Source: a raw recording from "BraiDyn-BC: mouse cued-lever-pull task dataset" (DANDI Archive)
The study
25 mice were imaged across the dorsal cortex during 15 sessions of learning to pull a lever after a tone for water, and also at rest and during sensory stimulation under anaesthesia. The collection asks how cortex-wide activity relates to movement and to behavioural change.

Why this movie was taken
It is one awake resting-state recording, before the first training day, of a head-fixed female VGluT1-Cre::Ai162 mouse (VG1-GC#130, 192 days old). No tones or rewards; the lever is free to pull. GCaMP6s in excitatory neurons reports population calcium through the intact skull, not single cells. Left panel: blue-excited fluorescence. Right panel: blue minus violet dF/F, against each pixel's 25th percentile in the clip, -7.4% (black) to +40.1% (white); some blood-flow signal can remain on vessels. Olfactory bulbs top, visual cortex bottom, left hemisphere left. The clip is an excerpt, 0 to 59.4 s, 199 frames about 0.3 s apart, each averaging 9 raw frames; motion-corrected by the authors, no bleaching correction stated. Scale not recorded. Lever pulls: 36.2, 37.8-38.5, 38.9-39.3, 39.6-40.0, 44.8-45.1, 45.7-46.8, 47.7, 48.7 s. Lick contacts: 23.2, 35.7, 36.8-37.3, 45.2 s. Load-sensor body movement was highest at 34-40 and 46-50 s.

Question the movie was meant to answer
How does activity across the dorsal cortex vary at rest, and does it relate to spontaneous movement?

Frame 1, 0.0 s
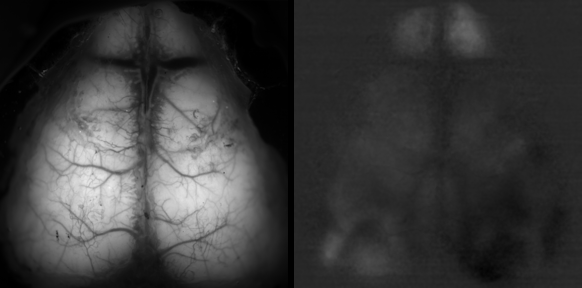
The mouse's dorsal cortex is a sheet of interconnected areas running from frontal motor cortex behind the olfactory bulbs, through somatosensory and retrosplenial cortex, to visual cortex at the back. VGluT1-expressing excitatory neurons here carry GCaMP6s, which brightens as calcium enters during spiking and synaptic input and fades over roughly a second. Each pixel therefore pools many cell bodies and much neuropil, weighted toward the upper layers. Blood absorbs the light, so surface veins and the midline sinus stand out dark in the raw view. In other awake mice, callosal and thalamocortical connections make activity largely bilaterally symmetric, and movement and arousal raise it broadly. With no cues or rewards, this recording asks how much activity arises spontaneously and how much follows the animal's own movements.

At the start the cortex is quiet: frontal, somatosensory and midline areas sit close to their low-activity baseline. The olfactory bulbs are the most active region, the right more than the left, probably mitral and tufted cells driven by sniffing or ambient odour. Posterior cortex is asymmetric, with modest foci in left visual and lateral areas while the right visual region lies below baseline; residual blood-volume signal could contribute. No pull or lick is logged at this moment.

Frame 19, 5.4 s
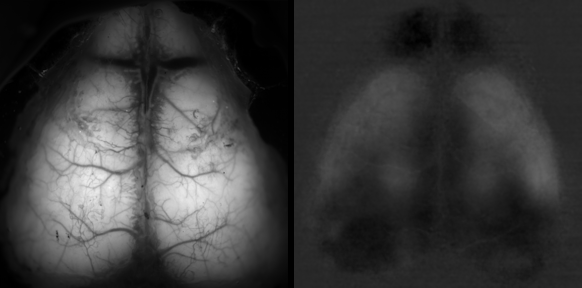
Without any logged pull or lick, and with low body movement, excitatory activity moves through a succession of cortical patterns, each lasting about a second or less, so the resting cortex is far from static. A weak, widespread rise, including visual, retrosplenial and medial frontal cortex, appears at 0.9 s, peaks at 1.2 s and subsides by 1.8 s. Right visual cortex, below baseline at first, becomes the strongest cortical focus at 2.7-3.0 s (about 14%), so the opening posterior asymmetry was momentary. From 4.8 s both anterolateral frontal and lateral margins strengthen while visual cortex sinks, reaching the display floor at 5.1 s, so front and back of the cortex move in opposite directions. By 5.4 s the margins stay active at roughly 7% and visual cortex is returning toward baseline. The near-mirror symmetry suggests shared callosal or thalamic drive; small face or whisker movements that neither sensor detects are another possibility.

The olfactory bulbs dip at 0.6 s, recover to more than 10% by 1.5 s, then fall below baseline between 4.5 and 5.4 s. A change in sniffing could explain this, though residual blood signal may contribute. Their level does not simply follow cortex: both are raised at 3.6 s, but they diverge at 5.4 s.

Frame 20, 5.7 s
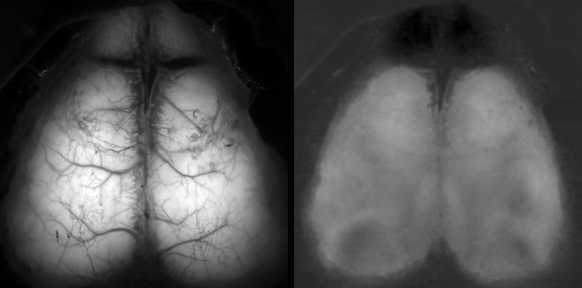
Excitatory populations across almost the whole dorsal cortex become active together within about 0.3 s, the largest and most synchronous event so far. At 5.4 s activity was confined to the frontal and lateral margins and a few somatosensory patches. Now it also fills medial motor cortex, retrosplenial cortex beside the midline and most of visual cortex, reaching roughly 11-18% dF/F. The earlier pattern may have been its leading edge, although a fainter frontolateral pattern at 2.1-2.4 s led to no burst. Lateral visual patches, clearest on the left, remain weaker, so recruitment is not uniform.

The bilateral spread probably reflects shared thalamic or arousal-related drive, amplified by cortical connections. No pull or lick is logged and body movement averages less than half its session mean, which argues against a large movement but not against a facial one. Abnormal synchronous discharge, known in some other GCaMP6 lines as brief, nearly always bilateral events (PMC5604087), cannot be excluded. The olfactory bulbs stay below baseline, which argues against a lighting change, and the jump is faster than blood flow usually responds.

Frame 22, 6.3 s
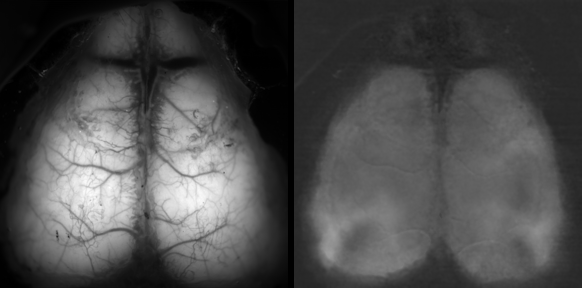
The cortex-wide burst peaks and largely collapses within 0.6 s, so the activity at 5.7 s was still its rising phase. By 6.0 s excitatory populations reach roughly 25-30% dF/F over most of both hemispheres, and posterolateral cortex around the visual areas, left more than right, approaches the 40% display limit. The weaker lateral visual patches persist as islands inside this ring, which probably includes higher visual and neighbouring association areas; strong local recurrent excitation there is one possible cause.

By 6.3 s frontal and midline cortex fall to about 10%, while the posterolateral foci fade but stay highest. Frontal signal thus falls by nearly two thirds in 0.3 s, faster than the mean half-decays of about 0.36-0.65 s reported for GCaMP6s transgenic mice, although those vary widely between cells (PMC4177405). This fits a brief, synchronous discharge that ends abruptly through inhibition or loss of drive. The blue-excited fluorescence alone falls just as fast, so violet subtraction does not create the pulse shape. That shape keeps abnormal synchrony plausible; an arousal or small facial movement is also possible, but no pull or lick is logged. The olfactory bulbs recover toward baseline as cortex declines.

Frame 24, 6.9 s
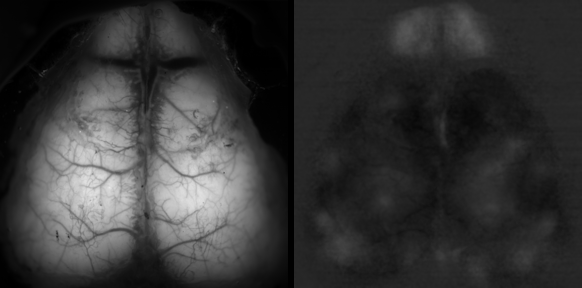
The excitatory cortex leaves the burst for a quiet state, while the olfactory bulbs become the most active region. Frontal and midline cortex are already near or below baseline at 6.6 s, when posterior and posterolateral areas still hold a few percent. By 6.9 s most cortex is slightly below baseline, leaving faint, roughly bilateral parietal-somatosensory and posterolateral foci. The weak lateral visual patches no longer stand out as islands, so their relative suppression was probably temporary.

Inhibition or lost excitatory drive probably silences the cortex, since signal returns to baseline within about 0.6 s of the peak. The blue-excited fluorescence drops in step, so violet subtraction is not the cause. In visual cortex the blue-excited view falls a few percent lower than the corrected signal, as expected if inflowing blood absorbs light there, but this is small beside the burst itself. Baseline is each pixel's 25th percentile, so a dip of a few percent is no deeper than an ordinary quiet moment. A transient bright streak along frontal midline vessels shows that some vascular signal remains. Both bulbs rise to roughly 5-8%, possibly with renewed sniffing. Still no pull or lick is logged.

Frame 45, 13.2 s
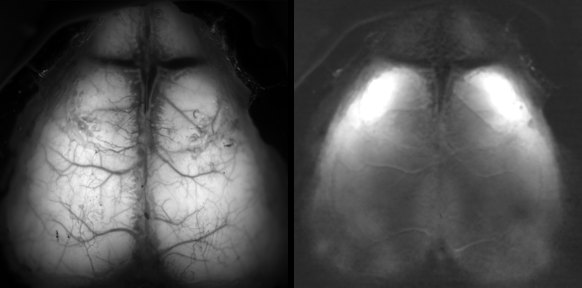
Excitatory activity alternates between posterior and frontal cortex before igniting strongly in anterolateral frontal cortex. After the post-burst lull, visual cortex fires at 8.1 s within 0.3 s, to roughly 34% on the right and half that on the left, with retrosplenial cortex at about 10%, then fades by 8.7 s. By 9.0 s visual cortex is suppressed on both sides. Frontal and lateral cortex rise briefly to about 10% at 9.9 s, and at 12.0 s a bilateral pattern links frontal motor, lateral somatosensory and retrosplenial cortex at roughly 5-12%. Then both anterolateral frontal fields leap from about 7% to 31% between 12.6 and 12.9 s and exceed the 40% limit by 13.2 s, tapering back along the lateral margins, with visual cortex only mildly raised.

These fields probably include tongue-jaw and other orofacial motor cortex, which lies about 2.6 mm lateral and 1.8 mm anterior to bregma in other mice and drives jaw opening (PMC6859494). An orofacial movement without spout contact is plausible; no lick or pull is logged and body movement is average. A weak frontolateral state precedes the event, but its onset is as abrupt as the 5.7 s burst, so abnormal synchrony stays possible. Sharpened vessel edges suggest slight brain motion or residual blood signal. The bulbs quieten by 8.4 s and only weakly fluctuate afterward.

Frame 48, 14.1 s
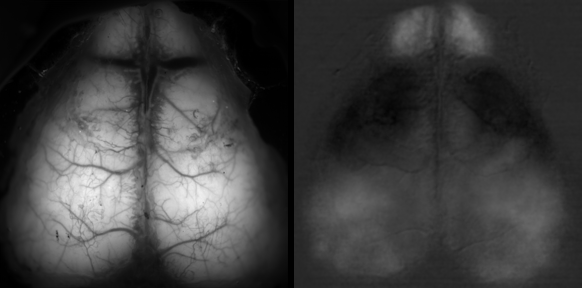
Excitatory activity in anterolateral frontal cortex collapses on both sides, and activity shifts to posterior cortex and the olfactory bulbs. The frontal fields fall from about 40% to roughly 18% within 0.3 s, are near baseline by 13.8 s and sit about 4% below it at 14.1 s. Posterior cortex settles into broad, roughly bilateral parietal and visual patches below 10%, while both bulbs rise to roughly 8-12%, possibly with sniffing.

Loss of drive plus local inhibition could end the frontal event. Its half-fall of about 0.3 s is at the fast end of GCaMP6s decay in other transgenic mice (PMC4177405), so firing probably stops almost at once. Frontal cortex dims equally in the blue-excited view, so violet subtraction is not the cause; inflowing blood absorbing light may add a percent or two. The undershoot's sharp right edge along a surface vein supports a vascular share.

Cortical collapse with rising bulbs resembles the sequel to the 5.7 s burst, though here the bulbs begin to climb while frontal cortex is still falling. Unlogged orofacial movement remains plausible.

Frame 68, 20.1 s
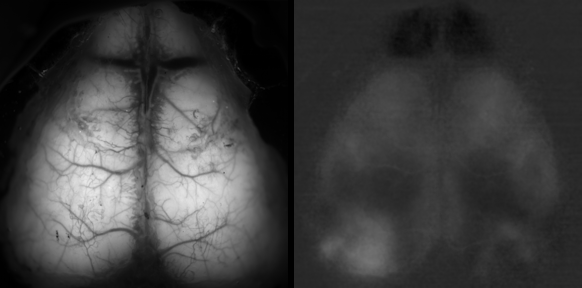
Excitatory activity returns to brief, moderate patterns, all below about 20% dF/F and with no logged pull or lick. The frontal fields deepen to the display floor at 14.4-14.7 s while lateral somatosensory cortex, probably including whisker areas, stays active on both sides. By 16.5-16.8 s frontal and lateral cortex are suppressed again. At 17.1 s retrosplenial cortex lights up as paired, sharply bounded strips beside the midline, together with visual foci. Within 0.3 s this spreads: at 17.4-17.7 s frontal motor and lateral somatosensory cortex on both sides reach roughly 15%, the main event of this stretch, with visual cortex left behind. It drains backward through a weak, broad pattern at 18.0 s, leaving frontal cortex below baseline at 18.6 s.

A trough then deepens until 19.8 s, when nearly the whole cortex lies below baseline. At 20.1 s left visual cortex leads at about 11% with the right near baseline, so activity is not always mirror-symmetric; local or eye-specific input is possible. The bulbs are low during the 17.4 s event, climb to roughly 12% by 18.9 s as frontal cortex collapses, then fall with cortex to below baseline. Sniffing or residual blood signal could contribute.

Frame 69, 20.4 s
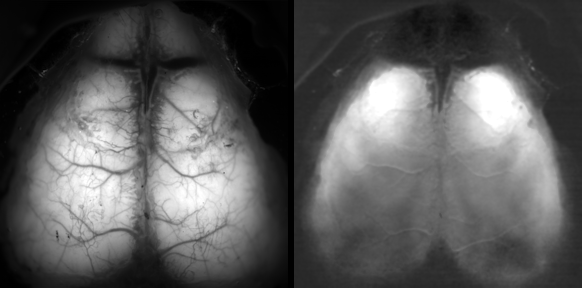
Excitatory populations in anterolateral frontal cortex ignite on both sides within 0.3 s, rising from about 5% to the 40% limit. A graded rise extends back along the lateral, probably face and mouth somatosensory, margins, while medial motor and parietal cortex rise to roughly 15-25%. Visual cortex is largely left out, at about 5% on both sides once the left focus of 20.1 s fades.

This closely repeats the 13.2 s map, with the same abrupt onset, suggesting a recurring motor-somatosensory network state, probably synchronised by callosal and thalamic loops. Unlogged jaw, face or whisker movement could drive it; no pull is logged, body movement is slightly below average and the next lick is almost 3 s away. Abnormal synchrony has to be taken seriously: in affected GCaMP6 lines, aberrant events are brief, exceed 10% dF/F, are nearly always bilateral, are largest in anterolateral cortex and often spare visual cortex (PMC5604087), as here. Bright vessel lines and the right field's sharp edge along a vein indicate residual blood signal or slight motion, but the broad frontal rise is too large and fast for blood flow alone. The bulbs stay below baseline, again opposing cortex.

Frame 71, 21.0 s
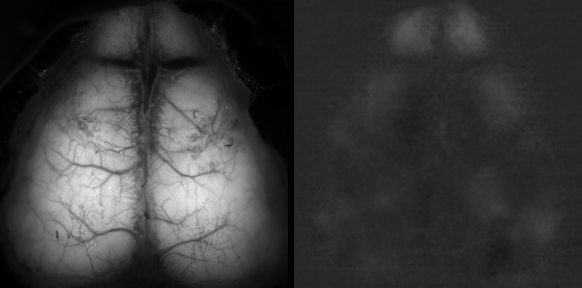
Excitatory activity in anterolateral frontal cortex collapses as abruptly as it ignited. The frontal fields drop on both sides from about 40% to roughly 18-20% within 0.3 s, while the lateral somatosensory margins fade in parallel, and by 21.0 s the frontal fields hold only 3-4%. Medial motor and most other cortex are at or slightly below baseline. Weak parietal and posterolateral patches remain, clearer on the right, while right visual cortex drifts from about 5% to just below baseline, so it shows no rebound.

The olfactory bulbs climb from below baseline to roughly 6% as cortex falls. After the events at 5.7, 13.2 and 17.4 s, this is the fourth large cortical event with this sequel, so the pairing recurs. Respiration-linked drive or a shared arousal change could cause it, but so could a common blood-flow effect. Inhibition and lost drive probably end the discharge, since the half-fall of about 0.3 s is at the fast end of GCaMP6s decay elsewhere (PMC4177405). The blue-excited view dims equally, so violet subtraction does not explain the fall. Still no pull or lick is logged; an unlogged facial movement or abnormal synchrony remains possible.

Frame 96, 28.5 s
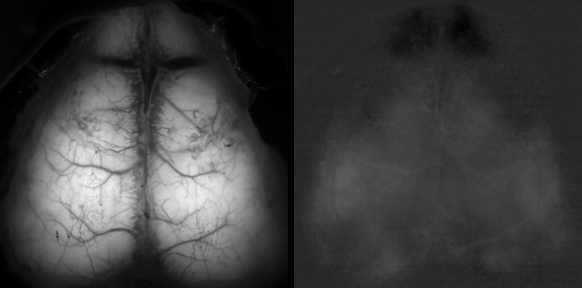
Excitatory activity alternates between posterior and anterolateral frontal networks. Frontal cortex first sinks to the display floor at 21.3-21.6 s. Then, within 0.3 s, visual cortex ignites on both sides at 21.9 s, to roughly 25% and near 30% at its posterolateral rim, with retrosplenial and medial frontal cortex; it fades by 22.8 s. This network is stronger than at 17.1 s and resembles the 8.1 s event. After the first logged lick (23.2 s), somatosensory and parietal cortex climb to roughly 17-19% by 23.7-24.0 s, visual cortex to 15% and the bulbs to 15-17%, without frontal ignition. Body movement is slightly above average here, so small movements may drive this. By 24.6 s frontal cortex is suppressed while visual cortex stays raised.

The anterolateral frontal map returns at 26.1 s at roughly 30%, when body movement is less than half its average and no lick or pull is logged, and is below baseline by 27.0 s. A logged lick without this map, and the map without a lick, weaken a simple licking explanation; other facial movements could still matter. By 28.5 s only weak, broad activity remains, mainly in lateral somatosensory cortex.

The bulbs are below baseline from 27.0 to 28.5 s, so a bulb rise does not always follow frontal collapse. Embossed vessel edges at 21.9-22.2 and 24.6 s suggest slight brain motion.

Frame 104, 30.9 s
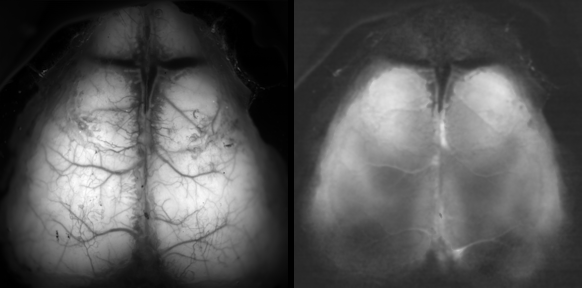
Excitatory populations in frontal motor cortex become strongly active on both sides again, this time together with lateral somatosensory and retrosplenial cortex. At 29.4 s only a weak anterolateral frontal rise appears, while posterior cortex sits below baseline. By 30.0-30.3 s faint frontal and retrosplenial activity flanks quiet parietal patches. The large event at 30.6 s keeps this layout, so it probably amplifies a network already weakly engaged. By 30.9 s the frontal fields reach roughly 30%, while visual cortex weakens and a brief right posterolateral focus fades, so activity shifts forward.

No pull or lick is logged, but body movement over 30-32 s already averages about 1.3 times the session mean, its highest level so far. A small body movement, rising arousal or unlogged facial movement could therefore drive the network. Bright midline vessels and surface veins, with the right field's edge along a vein, indicate a vascular or motion share. The olfactory bulbs recover from about -5% to slightly above baseline while frontal activity still climbs, so their recovery does not require frontal collapse.

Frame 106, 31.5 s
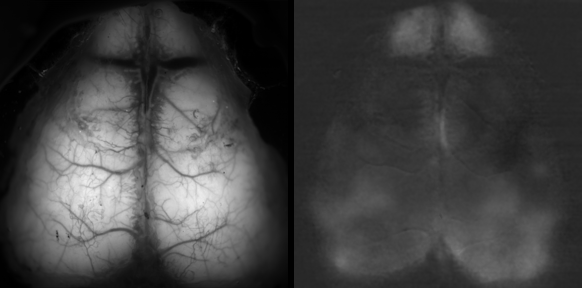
Excitatory activity in the frontal-somatosensory network collapses, leaving visual and parietal cortex and the olfactory bulbs as the active regions. The frontal fields fall from roughly 30% to about 13% on both sides within 0.3 s and lie near baseline by 31.5 s, with a small right lateral somatosensory patch slightly below it. Visual cortex, which was weak at the peak, does not follow: its posterolateral foci persist, and by 31.5 s broad, roughly bilateral posterior patches hold 5-10%, so activity shifts backward, as after the 13.2 s event.

The bulbs climb to roughly 7%, then about 10%, while the frontal fields are still falling. Their earlier return to baseline preceded the collapse, but the larger rise coincides with it. A linked change in sniffing and arousal is possible, as is shared blood signal.

Lost drive and inhibition probably end the frontal discharge, whose fall is again as fast as GCaMP6s usually allows and equally steep in the blue-excited view; the persistent midline streak indicates vascular residue. No pull or lick is logged.

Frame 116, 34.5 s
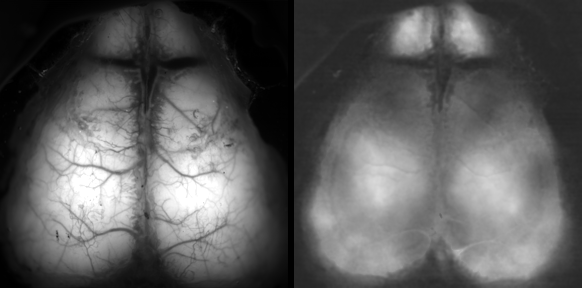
Excitatory activity leaves the suppressed anterolateral frontal cortex and builds in a new pattern, centred on paired medial somatosensory-parietal fields that probably include limb and trunk cortex. At 32.1 s frontal cortex is below baseline on both sides. The paired fields strengthen to roughly 20-25% at 33.0 s, joined by posterolateral visual cortex and a weaker medial frontal rise. They then partly fade, the left anterior part staying stronger, while lateral patches, possibly face or whisker cortex, dip. By 34.5 s they recover to about 30% and activity spreads to lateral and visual cortex, with frontal cortex least engaged.

Body movement is already about 1.6 times its session mean during 32-34 s and higher from 34 s, so postural or limb feedback, with arousal, probably drives both steps; preparation for the larger movement is also possible. The build-up resembles the pattern after the 23.2 s lick. The bulbs climb to roughly 25% alongside cortex, perhaps with faster sniffing, so the two need not oppose each other. Bright posterior vessel edges indicate some motion or residual blood signal.

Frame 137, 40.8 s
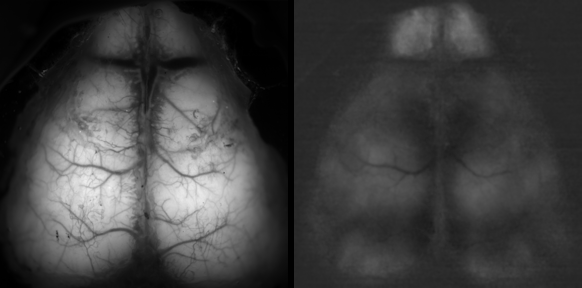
Excitatory activity stays high in somatosensory and visual cortex through about five seconds of body movement, then subsides within a second of the last pull. A left anterior somatosensory focus, possibly forelimb cortex, stands out at 35.1-35.4 s, about a second before the first logged pull. By 36.6 s both hemispheres carry strong somatosensory fields, which persist at roughly 20-30% through the pulls, with posterior visual cortex also raised. Limb and postural feedback plus arousal probably sustain this, unlike the brief earlier bursts. Frontal cortex is only moderate at 37.8 s and near baseline by 39.6 s, although pulling continues; no anterolateral ignition appears during or after the licks, further weakening a simple licking explanation for that map.

By 40.8 s, 0.8 s after the last pull, somatosensory and visual cortex hold only a few percent, while medial frontal and retrosplenial cortex are at or just below baseline. Body movement in this period is still above average but less than half its peak. The bulbs decline to roughly 11%, about half their level, possibly reflecting continued sniffing. Large veins darken from 36 s, as expected with movement-related blood inflow, but are darkest at 37-38 s and lightening by 40.8 s, so the late fall is probably mainly neural.

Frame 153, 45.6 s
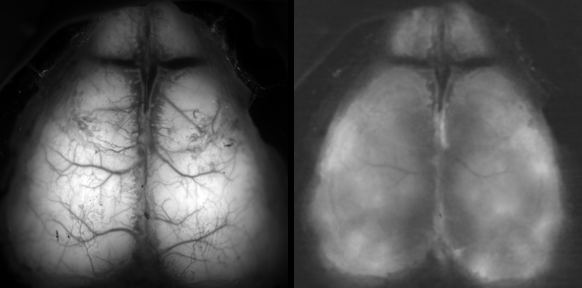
After the first pulling bout, excitatory cortex falls into a lull of weak, shifting patterns, then is re-engaged as the mouse pulls again. Visual cortex briefly holds about 10% at 41.4 s. At 41.7 s lateral somatosensory cortex, which had been active through the pulls, sits a few percent below baseline on both sides. Lost sensory feedback and inhibition probably contribute, and residual blood in the still slightly dark veins may add. A faint frontal rise and then a right-biased lateral somatosensory rise follow between 42.3 and 43.5 s, and the bulbs drop just below baseline at 42.9-43.2 s, perhaps as sniffing slows.

From 44.4 s paired somatosensory-parietal fields rise, reaching roughly 13% at 44.7 s, around the onset of the 44.8 s pull, while anterolateral frontal cortex stays quiet. The averaging window may overlap the pull, so preparation and feedback cannot be separated. By 45.6 s, after a lick and around the onset of the next pull, activity covers nearly all cortex at roughly 10-25%. It is strongest along lateral, probably face, margins and in somatosensory and visual foci, and weaker near the midline, consistent with arousal plus sensory feedback. The bright midline streak signals motion or blood residue. Frontal cortex reaches about 16% after the lick, but only as part of this broad rise, not as selective ignition.

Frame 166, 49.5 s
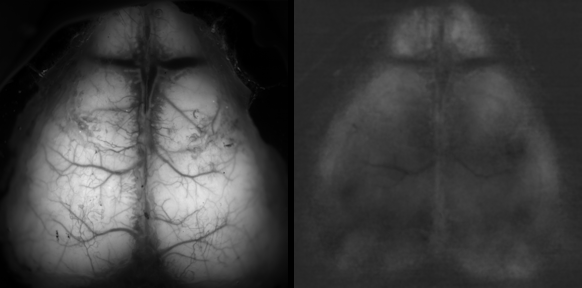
Excitatory activity narrows from nearly the whole cortex to paired somatosensory-parietal fields during the 45.7-46.8 s pull, stays high through the remaining pulls, then dies away. By 46.2 s these fields, probably including limb and trunk cortex, hold roughly 20-25% on both sides, while frontal activity declines towards baseline. This repeats the 36-40 s layout, supporting limb and postural feedback as the sustaining drive. At 47.1-47.7 s a left anterior somatosensory focus, possibly forelimb cortex, stands out between two pulls, as before the first pull at 35.4 s; preparation or feedback from the previous pull could explain it.

The olfactory bulbs keep climbing as cortex slowly fades, reaching roughly 32% and locally approaching the display limit at 48.3-48.6 s, perhaps with faster sniffing, then drop to roughly 9% by 49.5 s. Somatosensory-parietal cortex falls from 17% at 48.6 s to a few percent at 49.5 s, leaving a weak anterolateral frontal and lateral rise. This fall comes within 0.8 s of the last pull at 48.7 s, the same interval as at the end of the first bout. Body movement averages high over 48-50 s, but that average cannot show whether movement continued to the end, so loss of movement feedback remains the simplest explanation.

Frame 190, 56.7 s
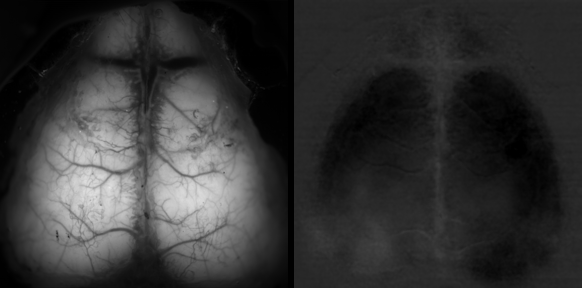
With movement over, excitatory cortex returns to brief spontaneous patterns and then repeats its anterolateral frontal event. From 50.7 s frontal motor and lateral somatosensory cortex pulse repeatedly to roughly 10%, at 50.7, 51.3, 52.5 and 54.0 s, with retrosplenial cortex joining at 51.3 and 52.8 s and visual cortex little involved. Weak parietal patches, stronger on the left, appear at 54.0-54.3 s. From 55.2 s both frontal fields rise, reaching roughly 25% at 55.5 s with lateral margins and medial motor cortex near 20% and visual cortex largely left out. This resembles the 20.4 s map and is broader than the 13.2 s one. No pull or lick is logged and body movement is below average, so gross movement is not required; unlogged facial movement or abnormal synchrony remains possible.

By 56.7 s frontal and lateral cortex lie about 5% below baseline, and only left visual cortex is faintly raised. Inhibition and lost drive probably produce most of this undershoot, with some blood inflow; the persistent midline streak indicates residue. The bulbs, below baseline at 51.9-53.1 s, are only near baseline now, so any rebound was absent or brief.

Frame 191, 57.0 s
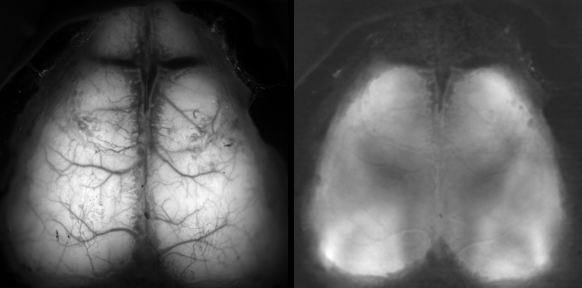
Excitatory populations across almost the whole dorsal cortex switch from undershoot to strong activity within 0.3 s, rivalling the 5.7-6.0 s burst and repeating much of its peak map. Both anterolateral frontal fields jump from below baseline to roughly 28%, and visual cortex, only faintly raised on the left before, reaches about 30%, nearing the display limit at its left posterolateral rim. Frontal and posterior networks, which mostly alternated earlier, can therefore also fire together. Parts of the paired somatosensory-parietal fields that led during pulling lag at roughly 10%, a nearly mirror-image gap that argues against limb feedback as the driver.

Shared thalamic or arousal drive, perhaps helped by rebound from the preceding quiet, probably recruits both hemispheres. No pull or lick is logged and body movement is below average; unlogged facial movement or abnormal synchrony remains possible. Cortex brightens by almost as much in the blue-excited view, and the midline vessel streak gives way to brighter tissue on either side, so the rise is mainly neural, with blood correction adding at most a few percent. The bulbs stay near baseline, uncoupled from cortex.

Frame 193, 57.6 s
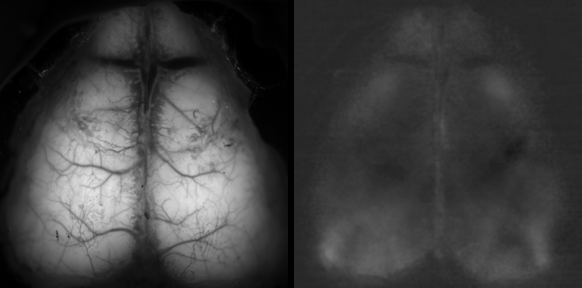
The cortex-wide burst ends about as quickly as it began, and excitatory activity shrinks to faint remnants of the same map. The fall has two steps. By 57.3 s most areas have faded only partly, with frontal and visual cortex still at roughly 20-25% and the left posterolateral rim near 30%. Within the next 0.3 s nearly everything collapses. Bilateral posterolateral and visual foci and the two anterolateral frontal fields keep about 5-10%, while medial motor cortex is near baseline and the weakly recruited parts of the somatosensory-parietal fields lie at or just below it.

Since the strongest areas fade last, as after the 5.7 s burst, one shared pulse probably loses its drive and is cut short by inhibition. The second step, a drop of three quarters in 0.3 s, is faster than GCaMP6s usually decays elsewhere (PMC4177405). A dark right lateral patch among surface vessels, with the midline streak standing out again, points to a blood share. The bulbs rise only to about 4%, a weak version of the earlier rebound. No pull or lick is logged; abnormal synchrony remains possible.

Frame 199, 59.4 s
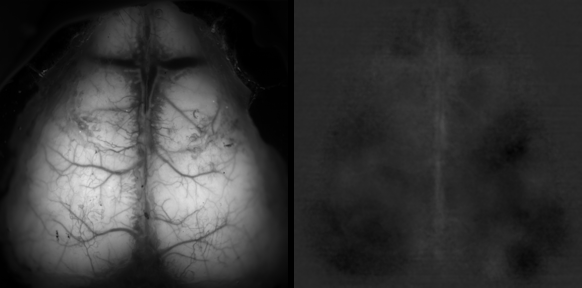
Excitatory cortex drops into the deepest undershoot noted so far, then partly reactivates. By 57.9 s most of both hemispheres lie below baseline. At 58.2 s nearly all cortex does, averaging about -5%, with well over a third of it at or near the -7.4% display floor and posterior midline cortex spared longest; the trough lasts until 58.5 s. Inhibition and lost drive after the burst probably silence these cells together. The blue-excited view falls further than the corrected one, so blood absorption accompanies the dip, but it changes little from burst to trough and probably deepens it only modestly. The olfactory bulbs stay mildly raised until 58.2 s, which argues against a lighting change.

Between 58.5 and 58.8 s frontal cortex rebounds abruptly, too fast for blood clearance alone, so excitatory cells probably resume firing. The anterolateral frontal fields lead at about 5% on both sides, but this time the event does not grow. By 59.4 s frontal cortex is near baseline, posterolateral and right lateral cortex remain low, and the bulbs sit at baseline. No pull or lick is logged: large swings arise at rest without them, whereas pulling brought more sustained somatosensory activity.

